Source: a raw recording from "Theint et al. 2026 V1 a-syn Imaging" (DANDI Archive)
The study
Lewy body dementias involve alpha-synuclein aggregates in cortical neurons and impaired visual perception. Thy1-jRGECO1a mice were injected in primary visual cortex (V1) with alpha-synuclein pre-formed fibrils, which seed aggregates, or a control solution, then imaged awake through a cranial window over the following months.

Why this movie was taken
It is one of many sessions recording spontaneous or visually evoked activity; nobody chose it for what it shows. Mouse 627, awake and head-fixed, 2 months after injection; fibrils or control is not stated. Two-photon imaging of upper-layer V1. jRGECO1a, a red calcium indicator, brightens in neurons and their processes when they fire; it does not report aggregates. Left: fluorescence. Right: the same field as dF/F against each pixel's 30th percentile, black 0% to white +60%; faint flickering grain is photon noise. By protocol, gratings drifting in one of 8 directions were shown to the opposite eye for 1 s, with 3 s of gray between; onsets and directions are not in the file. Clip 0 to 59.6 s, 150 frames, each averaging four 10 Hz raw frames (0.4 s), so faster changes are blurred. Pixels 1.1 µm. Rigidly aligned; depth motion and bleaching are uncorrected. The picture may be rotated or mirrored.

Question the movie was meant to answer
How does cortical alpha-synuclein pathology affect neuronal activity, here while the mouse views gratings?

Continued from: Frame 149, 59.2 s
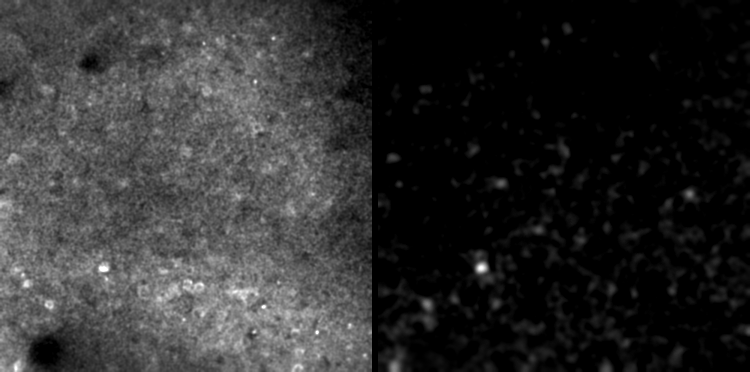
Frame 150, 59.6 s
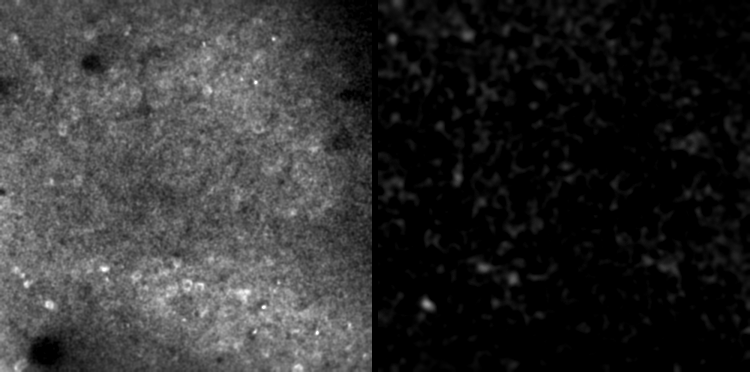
The neuron near the large vessel-like gap has almost lost its surge, and a neighbour nearer that gap now leads as the clip ends. A dim remnant stays in the same place, as calcium clearance would leave, and a loss within 0.4 s suits this fast indicator. Steady dots have partly regained their brightness and ring-shaped somata on the far side look sharper, so a depth shift probably also contributes and the 59.2 s surge may not all have been spikes.

The neighbour is better evidence for firing: it was moderately active at 59.2 s, has brightened in place, and lies over a soma visible in both frames. A second cell nearby is newly but weakly raised.

Weak neuropil signal has faded around the band and appeared on the opposite side, which could be shifting input or tilted focus. The patch is quiet at the point in the 4 s cycle where it usually falls: over the clip, neuropil averaged higher in the same 2 s stretch of all 15 cycles than just before it. The last beat came at 57.6 s and the next would fall after the end. So regular a rhythm at the stimulus period is strong evidence of grating-locked drive, whether visual or through movements the gratings provoke. Nothing here identifies an effect of alpha-synuclein.

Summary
Pyramidal neurons in this V1 patch fire when synaptic input depolarises them. Calcium then enters, jRGECO1a brightens, and the signal fades within a fraction of a second as calcium is cleared. The patch alternated between near silence, brief firing in scattered neurons, and broad events in which neuropil rose with several somata. The strongest neuropil peaks came near 0.0, 2.8, 6.8, 8.0, 18.4, 22.4, 30.4, 38.0, 42.0 and 51.2 s, with smaller ones at 13.6, 26.4, 33.6, 47.2, 55.2 and 57.6 s. Leading neurons mostly changed, but some returned, such as one soma at 30.4, 33.6, 38.0, 41.6 and 57.6 s. Troughs came near 5.6, 17.2, 24.8, 32.8, 53.2 and 56.8 s. The clearest isolated bursts were in cell-rich-band neurons at 20.8-21.2 and 45.6-46.0 s, while neighbouring somata stayed sharp.

Beneath this irregularity runs a 4 s rhythm, the stimulus period. It is the strongest rhythm in the neuropil, and neuropil was higher in the same 2 s stretch of all 15 cycles than just before it. About 50 of 240 brightening spots kept to the cycle, where two or three would be expected by chance. Steady dots and ring-shaped somata changed by only a few per cent through the cycle, so depth movement does not produce it. Clear depth shifts were confined mainly to the first 3.6 s and about 59.2 s. The abrupt falls at 18.8, 38.4 and 51.6 s came without sharpening and suit the indicator's speed.

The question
This movie shows that gratings still engage this patch: neuropil and about a fifth of the active spots follow the 4 s stimulus period. The same analysis finds no such locking in two black-screen recordings of this mouse, clear locking in mouse 306 viewing gratings, and none in mouse 13 viewing gratings. It cannot say how alpha-synuclein affects the activity. All treatments are unstated, so these differences cannot be called normal or pathological, and jRGECO1a cannot show which cells contain aggregates. Without onsets or directions, latency and tuning cannot be measured, and movements or arousal provoked by each grating could carry part of the rhythm. An answer needs stimulus-aligned responses, with running and pupil recorded, compared across fibril-injected and control mice, ideally with aggregates mapped afterwards.

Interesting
1. Locked spots prefer different parts of the cycle. Roughly half peak during the 2 s neuropil rise, others as it falls or is low. They could be neurons answering onset, later motion and offset, but some may be fixed structures that stand out when the haze dims. Confidence is moderate. Align each cell to logged onsets and directions.

2. Broad events come in two layouts: stronger in the cell-rich band (1.6-2.0, 6.8, 22.4, 51.2 s) or outside it (30.4, 38.0 s). Direction-specific or retinotopic input could do this; arousal is an alternative. Map receptive fields and image axonal calcium using repeated, timed gratings.

3. A vessel-side cell and a neighbour toward the band are often raised together, including throughout 0-3.2 s and at 59.2 s, when the tissue sat at a different depth. At 26.4 s both signals are missing. Shared focus probably explains much of this, yet the neighbour follows the 4 s cycle and the vessel-side cell does not, so they are not simply coactive partners. Test whether their correlation survives volumetric motion correction.

